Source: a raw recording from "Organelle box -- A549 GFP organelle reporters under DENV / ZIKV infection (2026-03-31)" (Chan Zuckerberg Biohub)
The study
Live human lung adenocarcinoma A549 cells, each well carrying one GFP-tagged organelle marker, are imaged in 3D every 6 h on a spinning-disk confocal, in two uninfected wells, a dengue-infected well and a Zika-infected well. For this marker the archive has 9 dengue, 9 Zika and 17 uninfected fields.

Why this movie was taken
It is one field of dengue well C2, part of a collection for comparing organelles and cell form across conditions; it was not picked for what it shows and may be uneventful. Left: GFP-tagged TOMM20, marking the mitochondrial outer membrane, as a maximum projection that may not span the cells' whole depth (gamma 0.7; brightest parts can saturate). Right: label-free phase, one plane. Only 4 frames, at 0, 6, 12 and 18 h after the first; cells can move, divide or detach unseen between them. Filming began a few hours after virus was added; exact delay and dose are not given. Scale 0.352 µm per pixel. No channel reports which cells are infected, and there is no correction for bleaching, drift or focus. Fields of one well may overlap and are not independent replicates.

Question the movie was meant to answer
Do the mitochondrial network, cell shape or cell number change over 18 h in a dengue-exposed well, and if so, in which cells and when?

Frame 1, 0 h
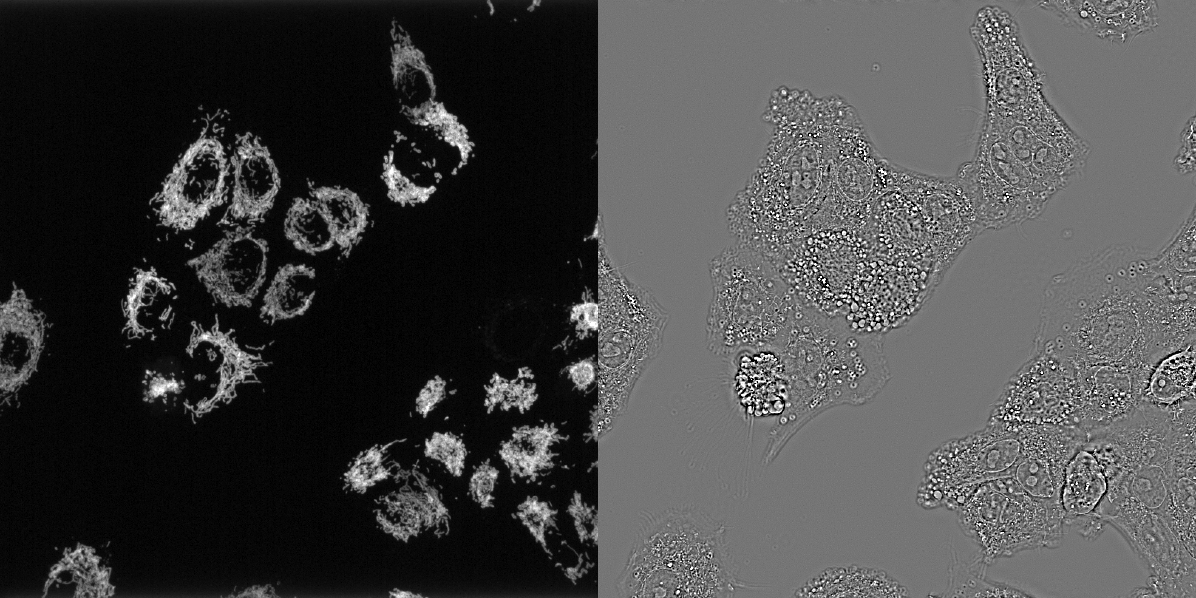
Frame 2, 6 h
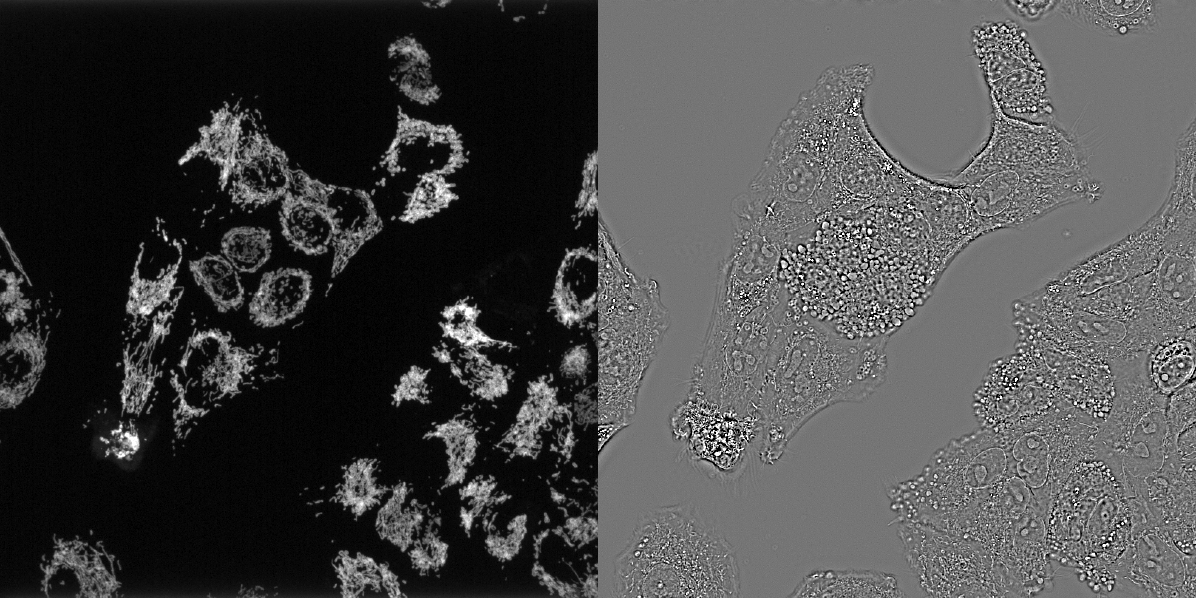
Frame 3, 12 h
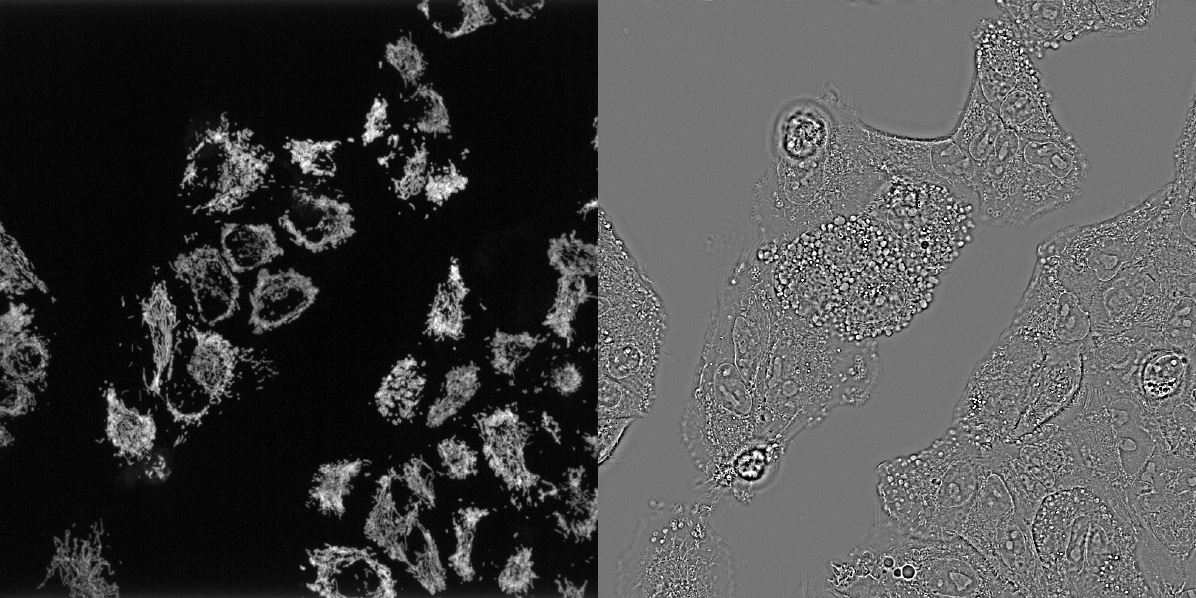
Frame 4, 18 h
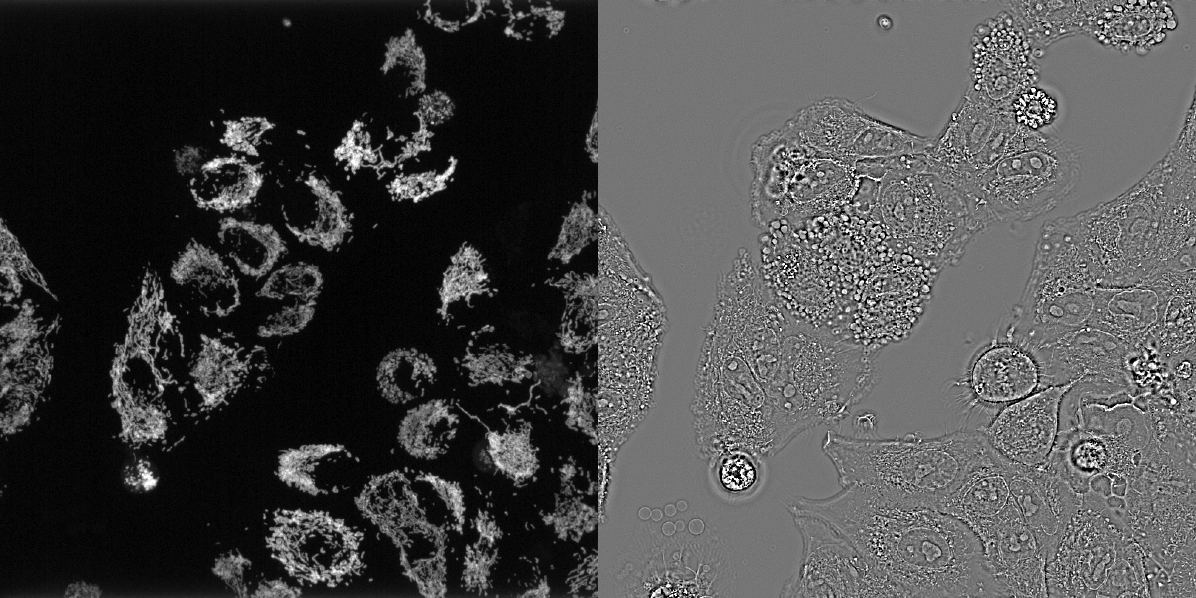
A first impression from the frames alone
Separate, stubby mitochondria up to six hours before apparent mitosis at the same site. Seen: at 12 h this cell's mitochondria are short, thick and separate while its neighbours keep threads. At 18 h a rounded cell at nearly the same position has no nuclear outline, a band-like centre and short mitochondria. Established: DRP1-driven fission breaks up the network around mitotic entry. Inference: if this is one cell, fragmentation may have begun long before rounding, or a stress-related fission or swelling episode came first. Thick, separate pieces could also be swelling, which ordinary pre-mitotic fission does not require.

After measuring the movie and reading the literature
A cell with broken-up mitochondria, later perhaps dividing
In a dengue-exposed well, one lung cancer cell had unusually short, separate mitochondria at 12 h, and a rounded cell with similarly short mitochondria sat in nearly the same place at 18 h; six-hour gaps leave open whether they are the same cell, whether it was dividing, and whether the virus mattered.

Three tests that the claim needs cannot be run: continuous tracking, a DNA marker and an infection marker. One that could be run, total fluorescence, came out against the two cells being the same.

What is seen is one flat cell at the free edge of the right-hand island, at 12 h, with mitochondria in short, separate rods while most neighbours keep threads. Its object length, 8.0 µm, is second shortest of 487 regions in six movies, and stays short at three thresholds. A neighbour in the same frame is shorter still by this index, and another index ranks the cell only at 13%. 'Thick' does not hold: ridge width is at the 37th percentile. The pieces look bold because the cell is bright. Swelling is unsupported.

At 18 h a rounded cell with retraction fibres and a central phase band lies about 15 pixels away, also with short mitochondria. It looks mitotic, but that is inference. Position favours one cell: typical matched shifts are 22 pixels, and the swap with its neighbour needs 47 and 51. Yet 12% of matched regions moved over 43 pixels, and GFP would have fallen by 53-59%, whereas the swap gives two similar losses of 21-33%. I put identity near 65%.

Other movies test whether fragmentation is the usual prelude. Of seven hand-picked rounded or domed reference cells, six have threads and one, in an uninfected well, has short granules. Of five with an earlier frame, none shows separate rods 6 h before. This small, unblinded sample argues against obligatory early fragmentation in these cells; it does not show that the cell here was abnormal. The full sequence appeared in 0 of 5 other movies.

The leading account is a cell already fragmented through heterogeneity or mild stress that later rounded (about 40%); different cells (35%) and ordinary G2 fission (20%) remain open. A dengue effect is unlikely: short regions occur in uninfected fields too, and dengue elongates mitochondria in Huh-7 cells.

The maximum projection can join or split overlapping mitochondria, and distorts segmentation in published tests. It is unlikely to explain the flat cell, whose neighbours are threaded in the same image, but it weakens lengths and total GFP in rounded cells.

No paper comes with the record. The nearest work opened reports fragmented mitochondria in G2 before mitosis. All that remains new is a possible lead time in one cell, unproven. Continuous imaging with a DNA marker would decide it.

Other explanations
Exclusive alternatives to the leading account:
1) Ordinary G2/prophase fission of the same cell, about 20%. For: short pieces before and during rounding; G2 fragmentation reported in fixed cells. Against: 0 of 5 reference cells show it 6 h earlier and 6 of 7 have threads when rounded.
2) Different cells (swap, or A divided or moved), about 35%. For: the swap fits integrated GFP better, and 12% of matched regions shift over 43 px. Against: shorter displacement for A=R; B's raised edges and finer network match L.
3) Swelling or pre-death rounding of the same cell, about 5%. For: R has no DNA marker; dying round cells lie nearby. Against: ordinary width.
Causes that could cut across these, not added: dengue-driven fragmentation, about 5% (against: Huh-7 report of elongation; short regions as frequent in uninfected fields; infection unknown). Projection, focus or density artefact creating A's look, about 5%: neighbours in the same frame are threaded, but the max projection joins or splits overlapping pieces and one phase plane can hide a nucleus.

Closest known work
Nearest, PMC3542011 (passages opened): mitochondria fragmented in CENP-F-marked G2 cells before mitosis. Same order of events; differs in fixed, staged cells, no per-cell lead time, no virus. Left as new here: only an unproven single-cell suggestion of up to 6 h lead.
PMC8595210 (passages opened): review; fragmentation in mitosis, but cites one study with similar morphology in interphase and mitosis, closer to most reference cells here.
PMC11076292 (passages opened): actin wave causing local, transient interphase fission; cell A is fragmented throughout.
PMC13418484 (passages opened): DENV-2 elongates mitochondria in Huh-7; opposite direction.
PMC13398926 (passages opened): maximum projection distorts mitochondrial segmentation.
PMC7785723 (abstract only): Zika fragments mitochondria in neural cells at 24 h.
PMC4441460 (abstract only): fragmentation from late G2 to mitotic exit.

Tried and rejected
Skeleton-per-object length did not single A out (13th percentile). Segmentation width is too quantised, so FWHM and autocorrelation were added; neither shows swelling. Control for the length index: visibly threaded DENV_5 and one UN2_6 mitosis-like cell gave 15-24 µm, but the threaded ZIKV frame-1 cell gave 6.5-10.5 µm, a second UN2_6 cell 10.6-16.4 µm and UN2_7 9-24 µm, so it cannot alone classify rounded cells. Whole-frame phase registration gave inconsistent shifts, probably because cells move. Off-target or dim comparison crops were not used. Added on re-check: displacement distribution, GFP match at three ellipse sizes and a count of reference cells. GFP favours the swap; displacement favours A=R.

